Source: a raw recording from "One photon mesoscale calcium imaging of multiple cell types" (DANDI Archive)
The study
The collection holds one-photon widefield recordings of the dorsal cortex of mice expressing GCaMP6 in one class of neuron: excitatory neurons (awake and anaesthetised) or PV, SOM or VIP inhibitory interneurons (awake). It was made so that cortex-wide activity can be compared across brain states and cell types.

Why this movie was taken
It is one of several awake recordings from the SOM line; nobody chose it for what it shows, and it may be uneventful. GCaMP6 is in somatostatin interneurons and brightens with calcium; the signal is pooled and single cells are not resolved. Both hemispheres are seen from above, front at the top. Left panel: fluorescence at 470 nm excitation, vessels dark. Right panel: 470 nm dF/F minus 395 nm dF/F (a largely calcium-insensitive reference, to reduce blood-volume signals), each against the pixel's median in this clip, smoothed, from -2.6% (black) to +9.1% (white). Vessel-shaped changes and flicker outside the brain are residual blood or movement signals. The clip is an excerpt, 0 to 59.7 s, 200 frames, each averaging 3 raw frames taken at 10 Hz. No motion or bleaching correction; the scale is not reliably recorded. No stimulus or behaviour is recorded.

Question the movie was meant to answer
Does the pooled calcium signal of SOM interneurons change across the dorsal cortex of an awake mouse, and if so where, when and how alike in the two hemispheres?

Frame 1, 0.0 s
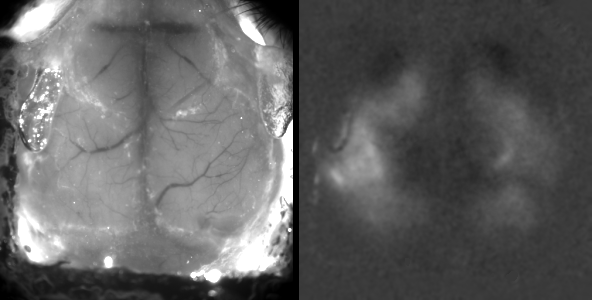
The somatostatin (SOM) interneurons are already active in a patchy, roughly bilateral pattern as the clip opens. These inhibitory cells, many of them Martinotti cells, are known from other work to be driven by local pyramidal cells and to inhibit their dendrites, often through axons in layer 1. Spiking admits calcium, which brightens GCaMP6. Each pixel pools somata, dendrites and axons from several depths, and modelling of excitatory-cell GCaMP lines suggests layer 1 supplies only a minority of such signals (PMC7647397). It therefore reports population activity, smoothed by the indicator's slow decay. SOM activity also shifts with arousal, differently in different cortical areas (PMC10216262). Neither arousal nor movement is recorded here, so the test is whether cortical regions change together or separately, and how closely the hemispheres match.

At this moment calcium stands a few percent above the clip median along a lateral arc in each hemisphere, from frontomedial, probably motor, cortex through lateral, probably somatosensory, cortex to posterolateral cortex. The left side (assuming an unmirrored view) is stronger, especially laterally. Medial parietal and retrosplenial cortex sit near their median, while anterolateral frontal patches on both sides fall slightly below it. That regional contrast argues against a uniform brightness shift. The short streak in right lateral cortex may be residual vessel signal, as may part of the left edge. One frame cannot show whether this activity is rising or fading.

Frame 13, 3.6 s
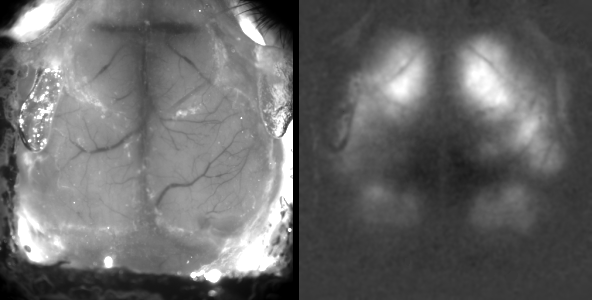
SOM interneurons shift their activity between cortical regions within seconds, mostly in mirrored pairs. The opening lateral activity was fading: by 0.6 s it has weakened while posterior, probably visual, cortex brightens on both sides, most strongly in a medial strip on the right. That signal subsides as paired frontal, probably motor, patches rise from 1.2 s to near their full strength, 7-9% above median, by 1.5-1.8 s, at first stronger on the left and joined by lateral, probably somatosensory, cortex. The frontal signal then persists to 3.6 s and spreads forward, outlasting a single indicator decay, so SOM firing is probably sustained there. Posterior calcium sinks below its median from 2.1 s to 3.3 s, lowest at 3.0 s, then climbs above it on both sides by 3.6 s, while medial parietal cortex stays low.

The hemispheres agree in timing better than in strength: lateral activity is now stronger on the right, reversing the opening bias. Common callosal, thalamic or arousal-related drive could pair them. The hairs beside the head shift at 0.6 s, with the posterior rise, which hints at movement, though no behaviour was recorded. Vessel-shaped lines crossing the frontal patches at 3.6 s reflect vessels masking the tissue or some residual blood signal.

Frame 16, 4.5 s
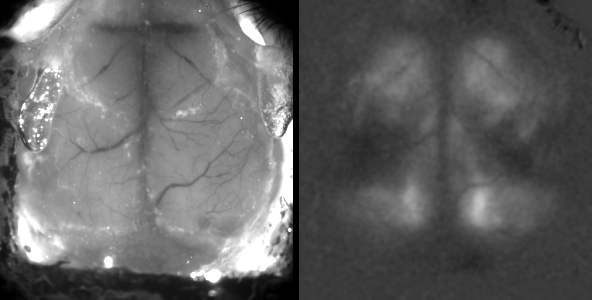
The sustained frontal SOM activity ends here, and calcium shifts to posterior and midline cortex. Posterior, probably visual, cortex brightens on both sides by 3.9 s while the frontal patches are still strong, so the two overlap rather than simply alternate. By 4.2 s posterior calcium is concentrated in paired medial strips, perhaps medial visual areas bordering retrosplenial cortex, stronger on the right. These have begun to fade by 4.5 s.

Frontal calcium falls between 3.9 and 4.5 s, as expected if firing drops and the indicator clears. Lateral, probably somatosensory, cortex falls below its median on both sides, while the previously low medial parietal and retrosplenial bands rise slightly above theirs. This opposite change argues against global arousal alone; changing local pyramidal drive, or VIP-cell inhibition of SOM cells, could contribute. Timing remains well matched between hemispheres. Hair flicker at 4.2–4.5 s hints at movement, and vessel-shaped lines advise caution about the weaker medial and lateral changes.

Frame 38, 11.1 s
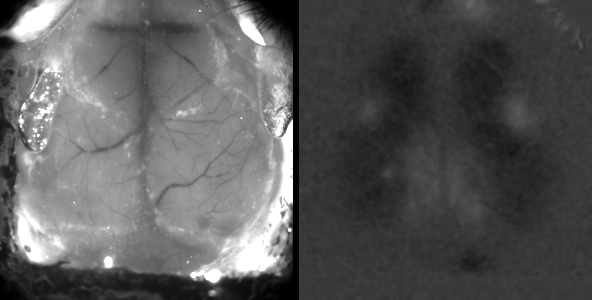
SOM interneurons run through another bilateral sequence, in which frontal and posterior cortex are for a moment active together, and then quieten across much of the cortex. After a lull around 5.1-5.7 s, with faint anterior frontal foci and then a right-biased lateral patch, calcium rises by 6.6 s in mirrored diagonal bands from frontal, probably motor, to lateral, probably somatosensory, cortex. By 7.8 s it is strongest in paired frontal patches and anterolateral cortex, while posterior cortex falls below its median. From 8.7 s lateral and then central and posterior areas join in, and at 9.3 s the frontal patches recover to about 5-6% as the medial posterior strips peak, at 8% on the right against 4% on the left. By 9.9 s the strips dominate.

This repeats the earlier frontal-to-posterior shift, reaching the same strips about 5 s later, which suggests shared circuits being re-engaged, probably by local pyramidal drive. The frontal patches stay in place while separate posterior areas light up, which looks more like successive recruitment than one wave travelling backward.

Small foci in front of the frontal cortex, possibly in the olfactory bulbs, brighten at 10.5-10.8 s, more on the right. By 11.1 s frontal and lateral calcium is below median, probably from reduced firing and indicator decay. Small paired anterolateral patches and faint medial parietal signal remain, so the quieting is not uniform.

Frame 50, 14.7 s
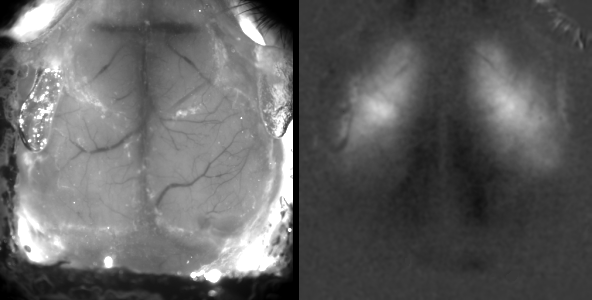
The SOM interneurons swing from their deepest frontal and lateral quieting so far to strong bilateral activity. The small paired anterolateral patches persist through 11.7 s. At 12.3 s right-biased lateral, probably somatosensory, cortex and paired posterior areas brighten, as the hairs beside the head jump. The medial posterior strips peak at 12.6 s and dominate through 12.9 s while frontal, probably motor, and lateral cortex fall far below their medians. The strips reappear about 3 s after their last peak without a preceding frontal rise, so the frontal-to-posterior order is not obligatory and the interval is not fixed.

The pattern then inverts. Calcium recovers first along the anterolateral margin, slightly ahead on the right at 13.5-14.1 s, and fills mirrored frontal-to-lateral bands by 14.7 s, as medial posterior cortex sinks below median. Such a steep rise suggests many SOM cells recruited together, perhaps by pyramidal drive around a movement, though behaviour is unrecorded. The trough at 12.9 s is at least as deep in the 470 nm fluorescence itself (about -3% anterolaterally) as after the 395 nm subtraction, so the subtraction does not create it.

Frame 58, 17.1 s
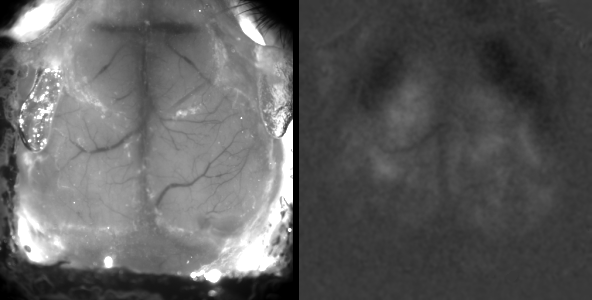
The SOM population's frontal-to-lateral burst peaks and ends while activity passes to more posterior cortex. The mirrored bands hold from 14.7 to 15.6 s, too long for one brief volley, so firing is probably sustained. Their strongest focus, probably in somatosensory cortex, favours the left at 15.0 s and the right by 15.6 s. A second, more posterior patch then lights up on the left, reaching about 5% by 15.9-16.5 s and separated at first from the other by a dimmer gap. Its right counterpart is weaker, near 2%. On the left, this looks more like successive recruitment of distinct areas than one smoothly travelling wave.

Frontal calcium falls quickly by 16.2 s, then anterolateral frontal cortex dips below median while central, perhaps limb sensorimotor, areas stay active. By 17.1 s these have largely faded and medial posterior cortex has returned near median. The hairs beside the head shift sharply at 16.8-17.1 s, so a movement may accompany this change of region. The anterolateral frontal dip is present in the 470 nm fluorescence itself, whereas the lingering central signal is partly a fall in the 395 nm reference, as expected if blood volume follows the burst.

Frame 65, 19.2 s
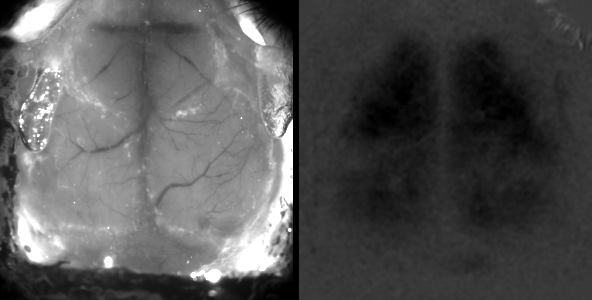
The SOM population completes another frontal-to-posterior sequence, then quietens across almost the whole dorsal cortex. By 17.4 s posterior calcium rises on both sides, stronger on the right, from medial parietal and retrosplenial into probably visual cortex, while frontal and anterolateral signal sinks. Paired foci in front of the frontal cortex, possibly in the olfactory bulbs, brighten with it at 17.4-18.0 s. The lateral part fades first, leaving mainly medial posterior activity at 17.7-18.0 s. By 18.6 s this too is gone, and posterior areas are already below median, sinking slightly further by 19.2 s.

Such a broad, symmetrical trough suggests a shared withdrawal of drive, perhaps less pyramidal input or more VIP inhibition, with indicator decay following. It is present in the 470 nm fluorescence, but at 18.6 s the frontal 395 nm reference stands up to 1% above its median, which points to less blood absorption rather than more and makes the subtracted trough look deeper. The midline sinus stays nearer median, darker than active cortex and lighter than quiet cortex, so some vessel lines may simply be vessels masking tissue signal.

The hairs beside the head lie away from their usual position at 18.6-19.2 s but make only small further shifts, so these frames do not test a link between movement and SOM firing.

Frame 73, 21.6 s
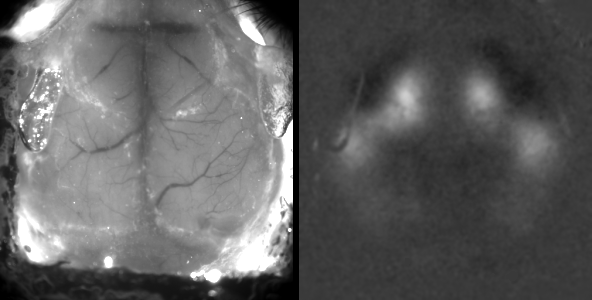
The SOM interneurons leave the broad trough through three distinct activity patterns in about two seconds. At 19.8-20.1 s, central and lateral, probably somatosensory, cortex activates in mirrored diagonal bands, much more strongly on the right, while frontal cortex stays low. The bands fade sharply by 20.4 s, as expected of a brief volley rather than sustained firing. Medial parietal and retrosplenial cortex rises modestly and evenly on both sides, clearest at 20.7 s.

By 21.3 s that activity is gone, and paired medial frontal, probably motor, foci light up with separate lateral, probably somatosensory, foci. They hold to 21.6 s, with the frontal focus stronger on the left, while anterolateral frontal cortex remains below median. Here medial posterior activity precedes the frontal burst, further weakening any fixed frontal-to-posterior order. Coactive motor and sensory areas could reflect long-range pyramidal drive onto local SOM cells. The curved streak by the left lateral focus follows the fixed rim of a reflective patch on the window and brightens with the cortex beside it, so it makes that margin less reliable but is not evidence of movement.

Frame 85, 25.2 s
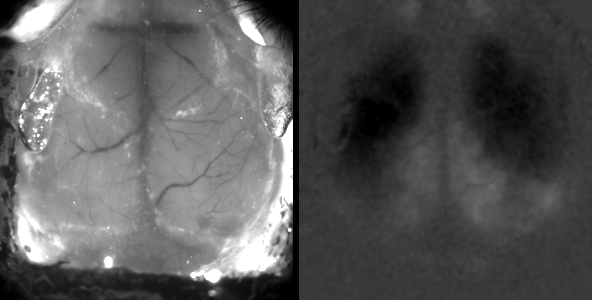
The SOM interneurons run two frontal-to-posterior sequences in quick succession, using different frontal territories. At 21.9 s medial parietal, retrosplenial and probably visual cortex brightens on both sides while the medial frontal and lateral foci are still active, and by 22.2 s those foci have largely faded and the posterior signal leads, stronger on the right. This too is gone by 23.4 s, when anterolateral frontal cortex, below median during the first burst, begins to rise, led by the right. By 24.0 s it is active on both sides and reaches lateral, probably somatosensory, cortex on the right. Posterior areas return at 24.6 s, 2.4 s after their last peak. Different frontal inputs may therefore converge on a common posterior response, perhaps through pyramidal projections.

Small paired foci in front of the frontal cortex, possibly in the olfactory bulbs, brighten with both posterior phases, at 22.5-22.8 s and 24.9 s, though blood or movement signal could contribute.

By 25.2 s frontal and lateral calcium is far below median and the remaining posterior signal, larger on the right, is fading. The 470 nm fluorescence falls by the same amount with the reference near its median, so reduced SOM firing and indicator decay probably explain this trough better than blood volume.

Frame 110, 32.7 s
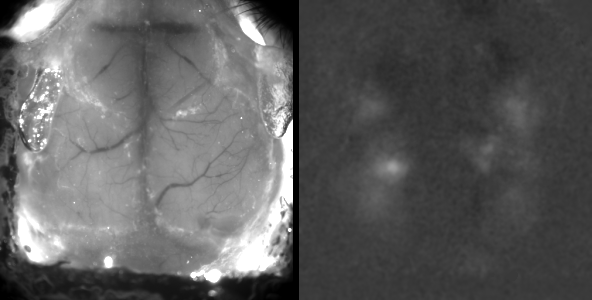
The SOM interneurons come out of the frontal trough into a quieter, more focal mode, with activity moving mainly among lateral areas. Most cortex is back near its median by 26.4 s, though frontal cortex still lags. A lateral, probably somatosensory, focus activates at 27.0-27.3 s, brightest on the right, and central and lateral cortex then activates strongly on the left at 28.8-29.1 s, while its right counterpart stays weaker. A faint posterior rise at 29.4 s is followed by a brief frontal and lateral low. By 30.3 s mirrored anterolateral bands are active as posterolateral cortex sinks below median, and by 31.2-31.5 s they have narrowed to two compact foci, stronger on the right.

At 32.7 s these foci are fading. A small, more posterior focus, first bright at 32.4 s, is strongest on the left, perhaps in trunk or parietal cortex, with a weaker, imperfectly mirrored partner. This resembles the left-led second patch at 15.6-15.9 s, supporting recruitment of discrete areas. Such compact foci fit local pyramidal drive better than global arousal alone.

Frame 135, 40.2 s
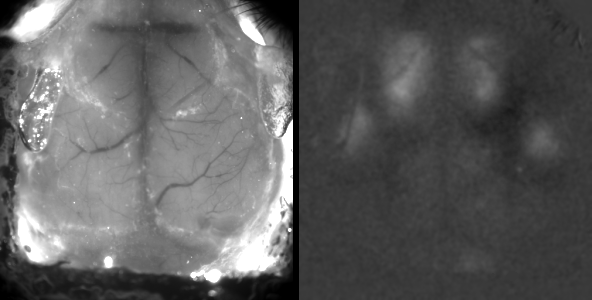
The SOM population leaves its focal mode and recruits widely separated regions, first in turn and then together. At 33.0 s medial parietal, retrosplenial and visual cortex brightens abruptly on both sides, around the small left focus and without a frontal burst before it, while frontal cortex sinks below median. The posterior signal shrinks toward the midline by 33.9 s. At 35.1 s paired central, perhaps limb sensorimotor, foci are active, much more strongly on the right, followed at 35.7 s by a mosaic of smaller patches. By 36.6 s activity fills medial parietal, retrosplenial and probably visual cortex, with strips along the midline toward the front, while anterolateral cortex is deeply quiet. The sinus is again intermediate, supporting vessel masking of tissue signal.

By 37.8 s the posterior signal is gone and paired anterolateral frontal foci have appeared. At 38.7-39.0 s larger frontal patches and separate, probably visual, patches are active together, with cortex between them low, as at 3.9 s. This pairing suggests long-range pyramidal coupling or two coincident inputs. By 40.2 s the visual signal has disappeared, while frontal activity persists, shifted slightly backward and joined by lateral, probably somatosensory, foci. Hair shifts at 36.3, 39.0 and 40.2 s hint at movement. The left lateral focus abuts a reflective edge and is less reliable.

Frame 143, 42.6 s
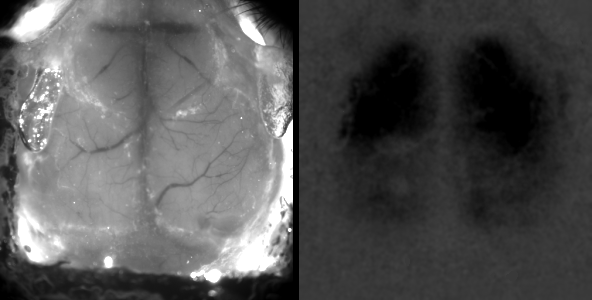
The SOM interneurons make another fast frontal-to-posterior shift, then fall into a deep bilateral trough. Within 0.3 s, calcium rises along both medial walls from frontal to retrosplenial, medial parietal and probably visual cortex, stronger on the right posteriorly. The frontal and lateral foci of 40.2 s fade as this happens. So abrupt a rise over such a long territory suggests a common input, or tightly coupled pyramidal drive, rather than slow spread. By 41.1 s only the posterior part remains strong, and it fades through 41.7 s, consistent with reduced firing plus indicator decay.

Anterolateral cortex sinks from 40.5 s, and the trough keeps widening into frontal cortex to 42.6 s, reaching the display floor, so its true depth is hidden. The 470 nm fluorescence falls by only about 1.5-2% here, while the 395 nm reference rises about 1% above its median, a sign of less blood absorption. SOM silence, perhaps from VIP inhibition or lost excitation, is therefore probably real, but the subtraction deepens it, and a blood-volume increase is not the explanation.

The possible olfactory-bulb foci return, brightest at 41.1-41.4 s, again around a posterior phase. The hairs shift repeatedly from 40.5 s and settle by about 42 s, so a movement may have just ended.

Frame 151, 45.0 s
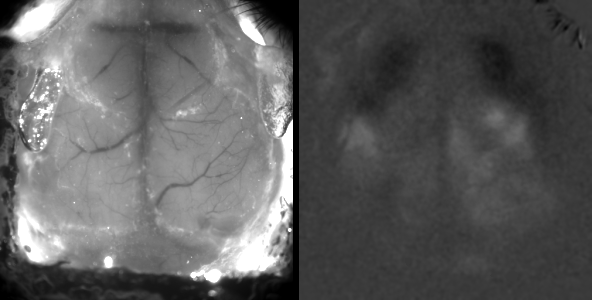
The SOM interneurons climb out of the deep trough from back to front, with the most anterior frontal, probably motor, cortex recovering last. The trough becomes clearly shallower by 42.9 s, and at 43.2-43.5 s central and lateral, probably somatosensory, cortex rises modestly in mirrored diagonal bands, at first more on the right. These mostly fade by 43.8 s, as expected of a brief volley, leaving a weak left lateral remnant.

A stronger recruitment follows. By 44.4-44.7 s compact right central and lateral foci are active, while the left signal is weaker and abuts a reflective edge. At 45.0 s a left lateral focus is clear, though that edge is less reliable, and right medial parietal, retrosplenial and probably visual cortex joins in, with only a faint left counterpart. Right-biased local or thalamic drive could explain this asymmetry.

Frontal cortex still lies below median, so posterior recruitment needs no preceding frontal SOM burst. By 44.1 s the 470 nm fluorescence there is at least as low as the subtracted signal, so its lingering low fits weak excitation better than a blood-volume artefact. The hairs jump at 45.0 s, hinting at movement alongside the broader activation.

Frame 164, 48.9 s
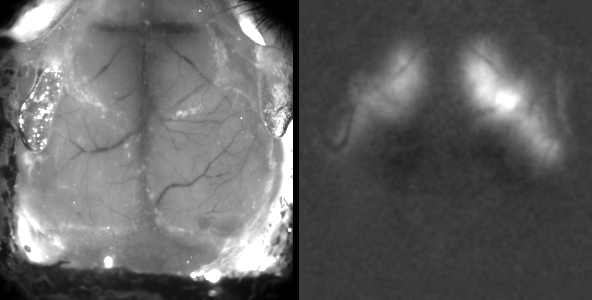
The SOM interneurons first complete the posterior activation and then light up visual and anterolateral cortex together, before the frontal part grows alone. The right-led posterior activity is strongly bilateral by 45.3 s, still larger on the right, so the left was only briefly delayed, while frontal and anterolateral calcium sinks deeply. The possible olfactory-bulb foci return with this posterior phase at 45.6 s. By 46.8 s only small paired central foci remain.

Anterolateral patches rise from 47.1 s and compact, probably visual, patches from 47.4 s on both sides, each stronger on the right. The visual patches peak at 47.7-48.0 s and fade through 48.6 s while the anterolateral patches hold. Frontal, probably motor, activity then grows steeply, reaching strong frontal-to-lateral bands by 48.9 s, at about 8% on the right against 4% on the left. Cortex between visual and frontal areas stays low, which favours long-range pyramidal or thalamic drive over local spread. The burst follows the visual activity, but since anterolateral cortex rose with or before it, this is not a simple back-to-front sweep.

Hair shifts have ended by 47.7 s, before the frontal burst peaks. Where vessels cross the bands, the dark lines may be masking or residual blood signal.

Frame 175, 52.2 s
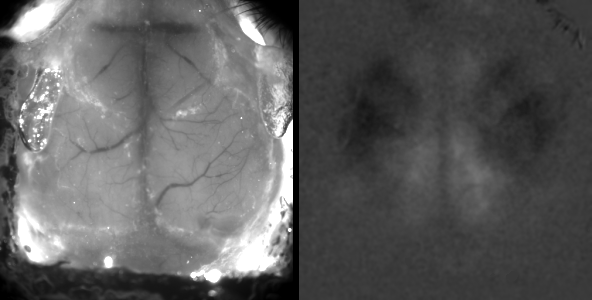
The SOM interneurons sustain one of the strongest frontal-to-lateral bursts of the clip, rally once, then hand activity back to medial posterior cortex. The left side catches up by 49.5 s, and both bands reach the display ceiling by 49.8-50.1 s, hiding the true peak. After a partial fall at 50.4-50.7 s the bands brighten again at 51.0-51.3 s, led by a right anterior frontal, probably motor, focus and including lateral cortex, so areas within the band do not rise and fall together. Activity lasting more than 2 s implies continued firing, probably driven by local pyramidal cells. The 395 nm reference drops about 1% during the burst, which slightly inflates it, but the 470 nm fluorescence itself reaches some 8%.

Medial parietal, retrosplenial and probably visual cortex sinks to its low at 51.0 s, then rises above median by 51.6 s while weakened frontal activity persists. So fast a reversal fits renewed SOM firing better than slow blood-volume change alone. By 52.2 s anterolateral cortex is below median and modest medial posterior strips remain, stronger on the right. The hairs shift most clearly at 51.6 s, after the peak, so any movement there accompanies the handover rather than the burst's start.

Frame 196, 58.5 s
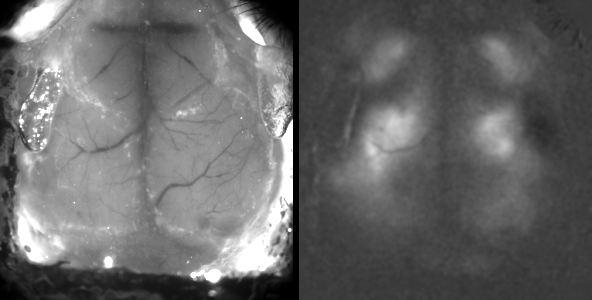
The SOM interneurons fire two short frontal volleys, each followed at once by medial posterior activity, then recruit the central cortex that had been most deeply quiet. Paired frontal, probably motor, foci are active at 53.1-53.4 s. At 53.7 s they collapse as retrosplenial, medial parietal and visual cortex rises on both sides, and both are gone by 54.3 s. The foci return more strongly, peaking at 55.2 s and then brightest on the right, and posterior areas rise again at 55.8-56.1 s, faintly stronger on the right and fading by 56.4 s. The hairs beside the head jump at 53.4 and 55.8 s, near each posterior onset, which hints at movement. After each cycle, central and anterolateral cortex lies far below median on both sides, and the 470 nm fluorescence is nearly as low as the subtracted signal, so most of the trough is not a product of the subtraction.

Recovery is left-led: at 57.6 s a left central-to-lateral patch is active while right central cortex stays low. By 58.5 s strong central, perhaps limb sensorimotor, foci are active on both sides, larger on the left, with separate frontal patches and diffuse posterior, probably visual, activity. So steep a rise out of the trough fits renewed pyramidal drive or release from VIP inhibition better than slow blood-volume change alone. The thin dark line crossing the left focus follows a vessel, so it probably reflects masking or residual blood signal.

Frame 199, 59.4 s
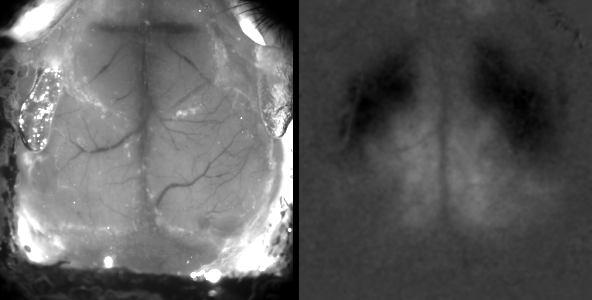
The SOM interneurons hand activity from separate frontal and central foci to a continuous medial posterior territory, ending in another frontal trough. Within 0.3 s, the frontal patches collapse while medial parietal, retrosplenial and probably visual cortex rises on both sides, stronger posteriorly on the right, with weaker strips running forward along the midline. The central foci fade more gradually into this broader signal. Part of that persistence is a fall of more than 1% in the 395 nm reference, probably blood volume following the activity, since the central 470 nm signal is near median by 59.4 s. Such near-simultaneous posterior recruitment favours shared input or coupled pyramidal drive over slow local spread.

Anterolateral calcium, already low on the right at 58.5 s, sinks on both sides to about 2% below median at 59.4 s, when posterior activity is fading too. The 470 nm fluorescence is just as low there, so reduced SOM firing and indicator decay probably begin this trough, with little help from the subtraction.

So far, SOM activity has changed repeatedly and regionally, with hemispheres usually matched in place and timing more closely than in strength. Frontal-to-posterior handover is common but not obligatory; its behavioural cause remains unknown.

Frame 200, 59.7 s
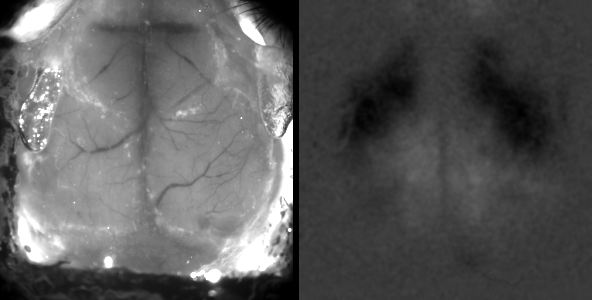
The SOM interneurons are ending their medial posterior activation. Within 0.3 s, medial parietal, retrosplenial and probably visual calcium falls by roughly half or more on both sides, leaving weak paired medial foci about 1% above median. The right-sided excess in probably visual cortex shrinks from about 0.8% to 0.5%, while retrosplenial signal is slightly stronger on the left, so the remnant is more even between hemispheres. A fall this quick over the whole territory suggests that shared drive has stopped and the indicator is clearing, rather than that activity is moving to a neighbouring area.

The anterolateral trough hardly changes, staying near the display floor on both sides. Because it holds while posterior calcium drops, the two are not simply opposite ends of one signal. Frontal SOM cells probably remain weakly driven or inhibited by VIP cells. The 470 nm fluorescence is equally low with the reference at its median, so blood volume is not needed to explain the low. The hairs shift again as the posterior activity ends, so a movement may be ending too, but no behaviour was recorded to test this. The clip stops before frontal recovery.

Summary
SOM interneurons inhibit pyramidal dendrites and, in other work, are driven mainly by local pyramidal cells. Here their pooled calcium never settled into one state. Activity moved between frontal (probably motor), lateral and central (probably somatosensory) and medial posterior (retrosplenial to visual) cortex, often within 0.3–1 s. Strong, mirrored frontal or frontal-to-lateral bursts came at 1.5–3.9 s, 14.7–15.6 s and 48.9–51.3 s, long enough to imply sustained firing. Frontal activity often handed over to, or overlapped with, posterior cortex (4.2, 9.3, 17.4, 22.2, 24.6, 40.5, 51.6, 53.7 and 55.8 s), but posterior activity also appeared without a frontal burst (12.6, 33.0, 45.3 s), and visual patches rose with anterolateral ones before frontal cortex at 47.4–48.9 s. Between about 26 and 33 s activity was weaker and more focal, with compact patches such as those at 31.2 and 32.4 s lighting up apart from their neighbours. Deep frontal and lateral troughs came at 12.9, 18.6, 25.2, 42.6, 57.0 and 59.7 s. Changing pyramidal drive, VIP inhibition and indicator decay could explain these swings. The troughs are present in the 470 nm fluorescence itself. Subtracting the reference deepens some (18.6, 42.6 s) by about 1% and inflates bursts by a similar amount.

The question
The movie answers it partly. The pooled signal clearly changes, by region and repeatedly: mirrored frontal-to-lateral bands are bright at 14.7 and 48.9 s, while at 59.7 s similar territory lies far below median and medial posterior cortex slightly above. The hemispheres match well in place and timing, less well in strength: paired regions correlate at 0.85–0.98 with no consistent delay above 0.3 s. Lateral activity favours the left at 0.0 s, the right band is brighter at 48.9 s, and the 32.7 s focus is strongest on the left. Posterior recruitment started on the right at 45.0 s. Unresolved are the cause, because behaviour was not recorded, the cells' firing rates, and how well the 395 nm reference removes blood signal.

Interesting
1. Anterolateral cortex usually sinks to its low within 0.3–0.9 s after a medial posterior peak (12.6, 36.6, 56.1 s), and the low can outlast the posterior signal (59.7 s). SOM networks may compete, perhaps through VIP cells, or one area may simply lose drive first. The pattern is fairly certain, the mechanism is not. Test with SOM-GFP controls, fuller haemodynamic correction and VIP silencing.

2. Hairs beside the head often jump as posterior activity starts (4.2, 12.3, 24.6, 45.0, 55.8 s): about two thirds of the largest jumps fall on fast posterior rises, which fill only a fifth of the clip. Movement or arousal may drive medial posterior SOM cells, as arousal does in posterior parietal cortex (PMC10216262). The coincidence is fairly certain, but hairs are a crude proxy and a shared cause is possible. Test with whisker, paw and pupil video.

3. Medial posterior activity near visual cortex is nearly always stronger on the right (4.2, 9.3, 22.2 s), while lateral bias switches sides and retrosplenial cortex is nearly even. This could reflect lateralised behaviour or uneven expression and optics. The bias is fairly certain here, its biological origin is not. Test across mice with behavioural video, after normalising for expression.

